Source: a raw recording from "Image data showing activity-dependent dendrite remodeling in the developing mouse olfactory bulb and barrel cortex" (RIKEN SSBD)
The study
The archive holds two-photon calcium imaging of the mouse olfactory bulb in the first postnatal week, when mitral cells prune their primary dendrites to a single glomerulus. Some recordings have no stimulus; others are amyl acetate trials at P6 in a control pup or in OSN-TeNT pups, whose olfactory sensory neurons express tetanus toxin light chain, a blocker of transmitter release.

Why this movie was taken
It is one of several OSN-TeNT odour trials, filmed in vivo at P6 with GCaMP6f in mitral/tufted cells (dendrites; glomerular layer inferred). Left: fluorescence, grey. Right: dF/F of the same field, black (0 or less) through purple and orange to pale yellow (0.3 or more), against a running 120 s median, so slow changes are reduced. One plane, 509 x 509 µm; 531 frames 1.128 s apart, each the mean of 2 scans, 0 to 599 s. Odour (1/1000 per archive, 1 in 100 per file name) lasted some tens of seconds at unrecorded times. Wakefulness is not recorded. Motion, focus drift and bleaching are uncorrected and affect both panels; fine speckle is noise.

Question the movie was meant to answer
What calcium activity, if any, do mitral/tufted cells show during an odour trial when sensory neurons express the toxin, and where and when in the field?

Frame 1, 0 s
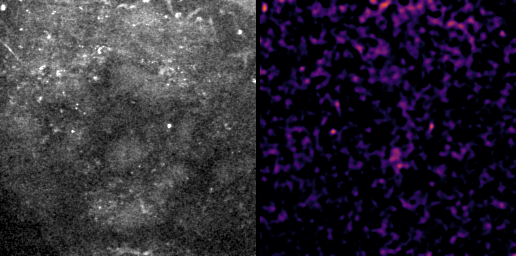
Mitral and tufted cells are the olfactory bulb's output neurons, and here they carry GCaMP6f, which brightens as calcium enters during spiking and synaptic drive. In the first postnatal week each mitral cell still has several primary dendrites and is pruning them down to one, whose tuft fills a single glomerulus. Normally, odour excites sensory neurons in the nose, their axon terminals release glutamate inside the glomeruli, and the tufts depolarise, with dendrodendritic excitation among sister cells amplifying the response. Tetanus toxin light chain cleaves the vesicle protein VAMP2, so in this pup sensory axons should fire but release little transmitter. The odour trial therefore asks what activity remains, whether leftover sensory input or activity generated within the bulb.

At the outset the network looks largely quiet. Baseline fluorescence shows hazy, rounded patches of neuropil, probably glomerular tufts, along with a few short processes and scattered bright puncta whose identity is unclear. The dF/F is mostly weak speckle, with no glomerulus clearly active as a unit. One small raised patch overlies a hazy neuropil patch near mid-field and could be a weakly active tuft, but a single frame cannot separate this from noise. The diffuse rise along one edge could equally reflect focus drift or early bleaching.

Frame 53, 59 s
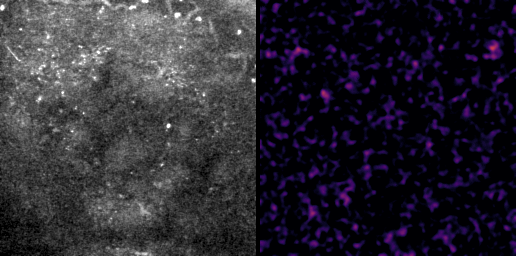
The mitral and tufted cells are mostly quiet through this first minute, but dendrites at two sites show brief, local rises in calcium. The small mid-field patch, on the flank of the rounded neuropil patch, stays raised for about 8 s, drops within roughly a second, and rises again at 29 to 31 s. Weak dF/F thickens across much of the field near 29 s and thins again by 40 s, a general change in signal, yet this patch rises above it. Return to the same place suggests one group of dendrites firing repeatedly. The rises are weak and the field is still settling in the first 25 s, so this remains probable rather than certain.

From 56 to 60 s a compact rise, about 0.06 in dF/F, lies beside a faint process near the edge of the field. It lasts four consecutive frames with no sideways jump of the tissue, so local dendritic calcium entry is likelier than drift. Neither site involves a whole glomerular tuft. Residual sensory release or activity generated within the bulb could drive such local firing, and because odour onset is unknown, the quiet elsewhere cannot yet be credited to the toxin.

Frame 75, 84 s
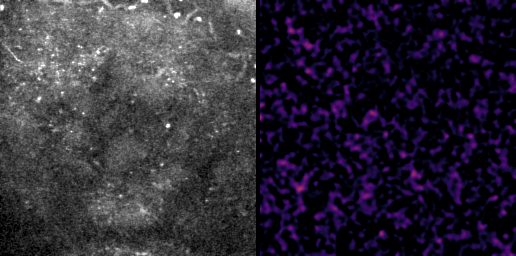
The mitral and tufted cells remain quiet from 59 to 84 s, with no tuft showing a sustained rise. The compact rise near the edge of the field ends within a second or two of 59 s and does not return. GCaMP6f signals can decay within a second or so once firing stops, so this fits a dendritic event of a few seconds rather than a maintained response. Weak dF/F thins around 67 to 71 s, then thickens over most of the field by 76 to 84 s. Its grains change place from frame to frame and do not fill the hazy, rounded neuropil patches, and the whole field brightens by about 1% at those moments, so a general shift in signal explains this better than synchronous firing.

Those patches and the brighter puncta largely keep their places, so the tissue has not moved far enough to hide a strong glomerular response. Weak or out-of-plane activity could still be missed, and the quiet cannot yet be credited to the toxin, because odour may not have arrived.

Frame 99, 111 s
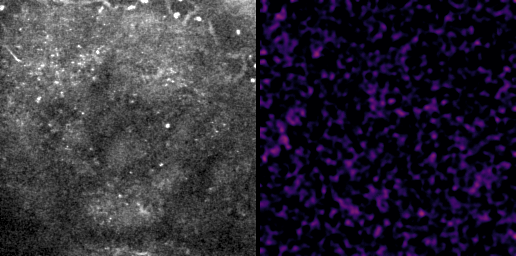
The mitral and tufted cells stay quiet through most of this interval, and only the last sampled frame hints at a change. From 88 to 106 s, weak dF/F rises appear in new places each time and are sparsest near 106 s; none persists across a hazy patch of neuropil.

At 111 s the weak rises become more clustered, notably near the lateral edge at mid-field and in two areas of the lower field. These lie roughly over or beside hazy neuropil patches, so several tufts could be starting to depolarise together, through residual sensory release or activity arising within the bulb. However, the rises are small and patchy, and seen once. Puncta and the fine lateral process also change sharpness and shape in this frame, so a slight tissue or focus shift is at least as likely. Synaptic drive would be better supported if the same patches stayed raised in later frames while the puncta held still.

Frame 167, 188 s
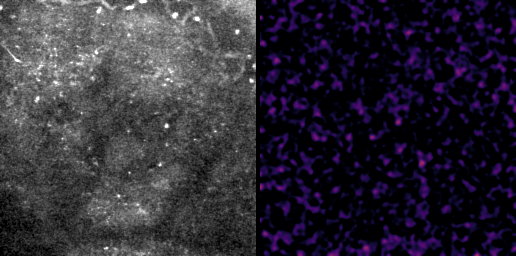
The mitral and tufted cells show no sustained activity in any glomerular tuft between 111 and 188 s. The clustered rises at 111 s are gone from the same patches by 123 s, so they were not the start of a maintained depolarisation; a brief burst or slight focus shift remains possible. Later rises, including a small mid-field one at 123 s, each appear in a single sampled frame. Weak dF/F thins to its sparsest at 175 s and thickens again across the field at 188 s, without outlining the hazy neuropil patches.

Those patches and the main puncta persist with only slight displacement, so a strong, lasting tuft response in this plane should have been visible. Other work describes spontaneous mitral cell activity at this age that arises within the bulb, but short bursts could fall between these samples, 12 to 14 s apart. The silence fits blocked sensory release, though odour timing remains unknown.

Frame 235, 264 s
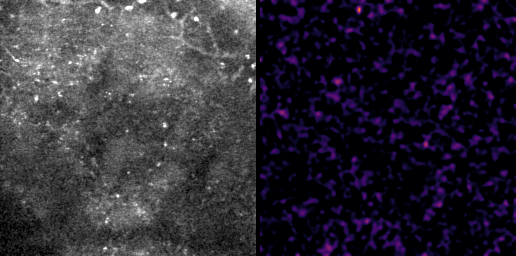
The mitral and tufted cells still show no sustained tuft activity from 188 to 264 s. The best candidate is at 226 s, when several weak rises cluster in the neuropil beside the punctum-rich zone, over an area roughly the size of a glomerulus. A brief, partly synchronous depolarisation of sister dendrites could produce this, but the cluster is absent at 214 s and gone by 238 s, and weak dF/F rises across the rest of the field at the same moment. It therefore remains a single-frame candidate, not an established event.

At 264 s the two sharpest rises sit on bright puncta, one of which is near mid-field. A neighbouring punctum looks elongated, and fine processes change clarity, so a small tissue or focus shift probably explains these points better than calcium entry. The hazy neuropil patches do not brighten. Continued quiet is compatible with the toxin blocking sensory release, but odour may not yet have been delivered.

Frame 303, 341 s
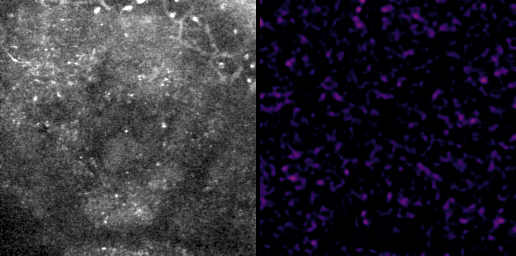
The mitral and tufted cells stay quiet from 264 to 341 s, with no glomerular tuft holding a raised signal. Weak dF/F thickens at 290 s, most densely around mid-field, and again at 329 s, but the mid-field cluster is gone by 303 s and neither rise fills a hazy neuropil patch.

One point does repeat: the mid-field punctum raised at 264 s is raised again at 277 s, then loses most of its rise by about 281 s. A small calcium-loaded structure could do this. However, the punctum dims only gradually against its surroundings and is still visible at 341 s, while a branching process near the field's edge becomes clearer. So slow a change, over minutes, fits gradual passage through the focal plane better than a calcium transient.

The larger neuropil patches persist, so a strong, lasting tuft response should still have shown. More than half the trial has passed without one, which is compatible with the toxin silencing sensory terminals, but without the odour times it cannot demonstrate it.

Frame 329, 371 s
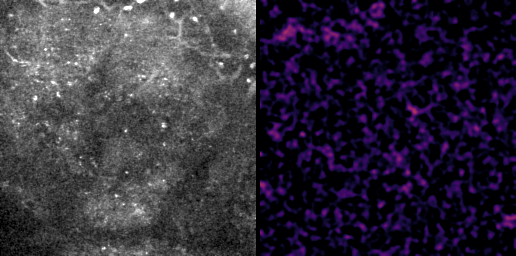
The mitral and tufted dendrites show a regional rise that lasts for seconds, in neuropil beside the punctum-rich zone, on the side away from mid-field. It begins at 363 to 364 s and is still raised at 371 s. Two separate patches, joined from about 365 s by a third at the field's margin, are raised over the same seconds, each flickering in strength, with dF/F of about 0.05 to 0.06 in the stronger ones. Several tufts or dendritic branches are therefore probably depolarising together rather than in turn. Recurrent glutamate release between dendrites could link them, and residual sensory release could also contribute; without odour times, neither is favoured.

A small mid-field focus also appears at 356 s and again near the same place at 371 s, each time for one frame and barely above noise, so it stays unproven.

Weak dF/F thickens over most of the field at 371 s, but the regional patches rise well above it. The tissue makes no sideways jump, and the fine process near the field's edge varies no more than usual, so movement is a less likely cause than local calcium entry. The large neuropil patches lower in the field show no clear response.

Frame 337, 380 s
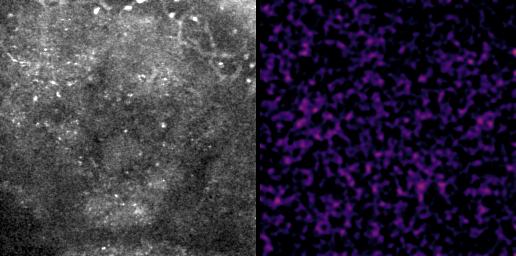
The mitral and tufted dendrites lose their regional rise within about a second, so it was a burst of roughly 10 s rather than the start of a lasting tuft response. The patch beside the punctum-rich zone reaches its strongest at 372 s, even as weak dF/F thins across the rest of the field, and the adjoining patch and the one at the margin are still raised at 373 s. By 374 s all three have fallen close to background. A field-wide signal shift cannot explain patches that strengthen while the field dims, and the tissue does not jump sideways when they end, so local calcium entry followed by an abrupt stop in firing is the likelier account. The joint ending suggests that these dendrites shared a common drive.

The mid-field focus is gone by 372 s and stays unproven. Signal is sparse at 375 to 376 s; the thickening by 380 s accompanies a rise of nearly 2% in brightness over the whole field and fills no glomerular tuft. For the regional burst, residual sensory release and activity generated within the bulb both remain possible.

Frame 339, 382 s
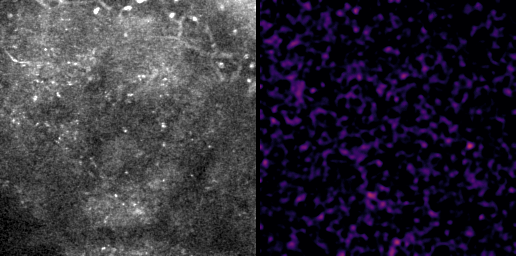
The mitral and tufted cells show no tuft-wide activity in these two seconds, and the widespread weak rise at 380 s did not lead into a response. By 381 s dF/F has thinned over most of the field, and the weak clusters seen at 380 s, including those in the lower field, have broken up rather than spread or strengthened. A patch beside the punctum-rich zone at 382 s is small and seen once, so it does not show that the earlier regional event has resumed.

The strongest point on the field's outer side at 382 s coincides with a punctum that has just become clearer, and another lies close to a punctum in the lower neuropil. Local calcium entry could do this, but a thin arched process joining the branching one also comes into view, so a slight focus shift is likelier. The large neuropil patches stay unresponsive.

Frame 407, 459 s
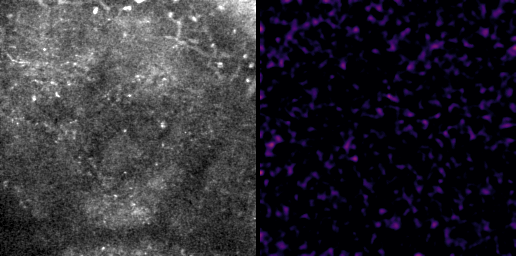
The mitral and tufted cells stay quiet from 382 to 459 s, and the brief regional burst of 363 to 373 s does not recur. The small patch beside the punctum-rich zone at 382 s is gone by 394 s. Weak foci in the nearby neuropil are brief and hardly exceed noise. One point does repeat: a bright punctum at the mid-field border of the punctum-rich zone flares for single frames several times between 436 and 457 s. A small calcium-loaded structure could do this, but slow drift carries sharp puncta across their own baseline and could produce the same flicker, so it is not evidence of dendritic firing. By 459 s dF/F is sparse again.

The large neuropil patches keep their places without brightening. A tuft response lasting as long as the odour, some tens of seconds, should have been obvious here. Its absence fits toxin-blocked sensory release, provided odour came in this window, which is unknown; weak or out-of-plane activity could still be missed.

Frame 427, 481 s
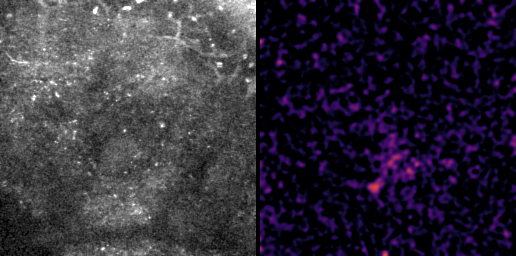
The mitral and tufted dendrites now produce the clearest local activity of the trial, a glomerulus-sized rise in calcium that peaks within about 3 s of its start. Apart from one punctum at the border of the punctum-rich zone, which flares for a single frame at 461 s, the tissue is quiet until 472 s. A patch appears at about 474 s on one flank of the rounded mid-field neuropil patch and strengthens to a peak at 477 s, when dF/F averages about 0.11 over a core some 60 µm across and its fringe spans roughly 100 µm. By 480 s the core has lost about half of that rise and become patchier, while a separate compact focus is raised toward the lower neuropil. The core is already recovering at 481 s.

The rise overlaps itself in every frame, and nearby puncta and the branching process keep their places, so calcium entry is much likelier than drift. The build-up over several frames suggests repeated firing or successive recruitment of dendrites, probably helped by recurrent excitation within a tuft. The later focus could be a neighbouring tuft or branch. Residual sensory release and activity generated within the bulb both remain possible, since odour timing is unknown.

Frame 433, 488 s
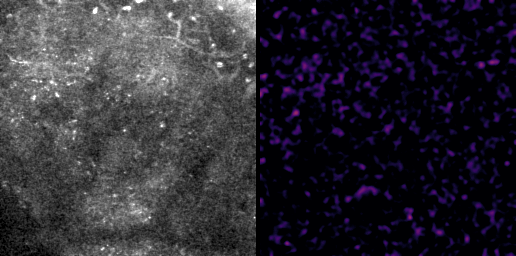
The mitral and tufted dendrites reactivate, then fall quiet, so the dimming at 481 s was a lull rather than the end of the event. Two adjoining foci between the rounded mid-field patch and the lower neuropil peak at 483 to 484 s, stay raised at 485 s and weaken by 486 s. The companion focus at the lower neuropil's edge fades more unevenly and leaves only a faint arc at 488 s.

The foci outlast many times GCaMP6f's single-spike decay, so firing probably continued or recurred, then stopped within a few seconds. Puncta hold their places and the surrounding tissue does not brighten alike, strengthening the case for calcium entry over drift. The activity curves around the rounded patch without filling it, suggesting dendrites along its border or a partly out-of-plane tuft. A weaker cluster below the punctum-rich zone, at 485 to 486 s, remains provisional.

Lasting about 13 s from 474 s, the episode could be an intrinsic burst or residual sensory drive; unknown odour times leave this open.

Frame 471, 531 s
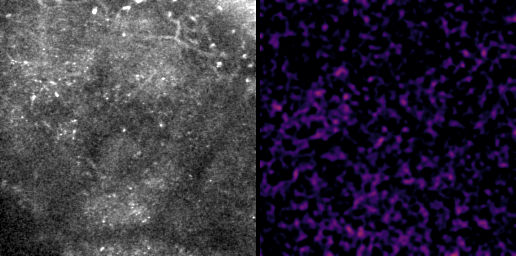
The mitral and tufted dendrites fall quiet after the 474 to 488 s episode, then reactivate more weakly at the same sites. The arc left at 488 s is gone by 495 s, and the active region stays at baseline until about 513 s. From 514 s its core beside the rounded mid-field patch rises again, to about 0.03 in dF/F, roughly a quarter of the earlier peak. It stays raised until about 523 s, then fades by 529 s. The companion focus at the upper edge of the lower neuropil joins in from about 518 s and stands out as a compact cluster at 524 s.

Return to both sites, with a similar outline, argues that the same dendrites or tufts are firing again; the tissue drifts smoothly through these seconds, and similar areas elsewhere in the field do not rise alike, so a focus shift is less likely. Such a pattern fits a recurrent burst: in other work at this age, sensory-independent, glomerulus-specific activity arises within the bulb through glutamate passing between dendrites (PMC11873734). Residual sensory release could do it too.

At 531 s dF/F thickens across the lower field and neighbouring neuropil without outlining single tufts. The whole field brightens by about 2% at that moment, so this is probably a general signal change rather than synchronous firing.

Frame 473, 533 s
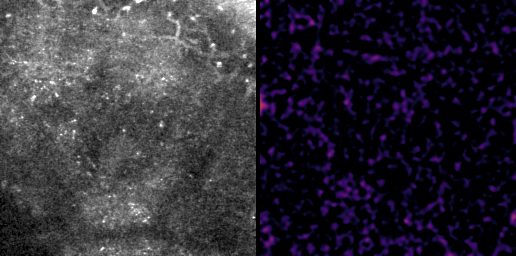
The mitral and tufted cells show no sustained tuft activity as the broad weak rise at 531 s clears. dF/F is still scattered widely at 532 s, then thins over most of the field at 533 s, including the neuropil on the lateral side. GCaMP6f could decay this fast, but the branching process loses clarity along one arm as another faint process appears nearby, supporting a focus or tissue shift over synchronous firing. The new rises at the field's margins probably share that cause.

One small, weak cluster stands out at 533 s along the upper flank of the lower neuropil, partly overlapping foci at 532 s and near the 524 s site. Dendrites there could be firing weakly, through intrinsic excitation or residual sensory release. The cluster is hardly stronger than the surrounding flicker and does not fill the tuft, so a renewed burst remains unproven.

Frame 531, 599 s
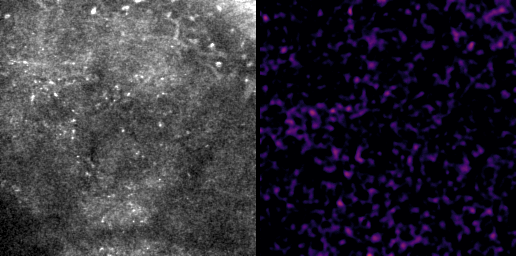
The mitral and tufted cells end the trial without another clear burst. The weak cluster near the lower neuropil at 533 s does not strengthen, and the sites active at 474 to 488 s and again at 514 to 528 s stay quiet to the end.

The main late candidate lies just below the punctum-rich zone. A compact, ring-like rise covers a small group of puncta at 578 s but is absent from the frames on either side, so it lasts about a second at most; weak foci nearby at 588 s and a loose band at 599 s overlap it little. Dendrites there could be firing briefly, but nothing persists. Very bright points at 564 and 597 s are each confined to a spot a few micrometres wide and a single frame, with no process or tuft around them, so they are unlikely to be dendritic responses.

Over the whole trial, then, the 474 to 488 s episode stands out as the strongest event, with a weaker return to the same place at 514 to 528 s and a separate regional burst at 363 to 373 s. This sparse, local activity is compatible with blocked sensory release plus occasional intrinsic firing, but without odour times or a control it cannot show that the toxin caused the quiet.

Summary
Mitral and tufted cells relay olfactory input from glomeruli. At this age they still prune extra primary dendrites. Odour normally makes sensory axons release glutamate onto their tufts, and excitation among sister dendrites amplifies the response; here tetanus toxin should block sensory release. GCaMP6f reports the calcium that enters during firing and synaptic drive.

The cells were mostly quiet, with a few local bursts. A mid-field site on the flank of the rounded neuropil patch was weakly raised for the first 8 s and again at 29 to 31 s. A compact rise beside a process near the field's edge lasted from 56 to 60 s. From 363 to 373 s several patches beside the punctum-rich zone were raised together and ended together by 374 s. The strongest event began at about 474 s at the mid-field site, peaked at 477 s over a core some 60 µm across with a fringe of about 100 µm, halved by 480 s, peaked again near 483 s and was gone by 488 s; a companion focus lay toward the lower neuropil. Both sites reactivated at roughly a quarter of that strength from 514 to 528 s. Rises seen once elsewhere, including 578 to 599 s, remain unproven. The large neuropil patches never brightened as whole tufts.

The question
The movie answers this partly. Sparse calcium activity is visible: one strong local episode between the rounded mid-field patch and the lower neuropil (474 to 488 s), its weaker return there (514 to 528 s), and a separate regional burst (363 to 373 s). The frames at 188, 380 and 599 s show no tuft-wide response. No strong response lasted tens of seconds, though weak or out-of-plane activity could be missed. Slow, smooth drift of about 16 µm over the trial had no jump at these events, and frame-to-frame thickening of weak dF/F followed 1 to 2% changes in whole-field brightness. In three other toxin-pup trials, the same search found one comparable local episode, of about 15 s, in another trial of this pup and none in the other two. The movie cannot say whether its episodes were evoked by odour or arose within the bulb, nor whether the toxin caused the quiet. That needs odour times, repeated trials and control pups.

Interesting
First, the mid-field site was active at 474 to 488 s and 514 to 528 s, and probably at 0 to 8 s and 29 to 31 s. One dendritic group may burst repeatedly. Confidence is fairly high for the late recurrence and low to moderate for the early rises, when the field was still settling. Other work at this age finds glomerulus-specific spontaneous activity that persists without sensory input and depends on glutamate passing between dendrites (PMC11873734), which would fit. Long stimulus-free recordings could test for recurrence, and blocking glutamate receptors locally would test whether it needs synaptic excitation.

Second, the 474 to 488 s event curved around the rounded patch and included separate foci with unequal decay, while the 363 to 373 s burst engaged several patches at once. Neighbouring tufts, or branches of mitral cells not yet pruned to one glomerulus, may have been recruited together. Confidence is moderate for the spatial pattern and low for this explanation. Sparse labelling with fast volumetric imaging could trace the active branches.

Third, many bright puncta persisted without clear calcium changes; one flared for single frames between 436 and 461 s, and another changed contrast over minutes, as slow focus drift would produce. They could be autofluorescent granules, phagocytes or calcium-loaded debris, perhaps from pruning, although nothing here shows pruning. Confidence is moderate that they are not ordinary active dendrites and low on identity. Spectral imaging, unlabelled littermates and microglial staining would help.

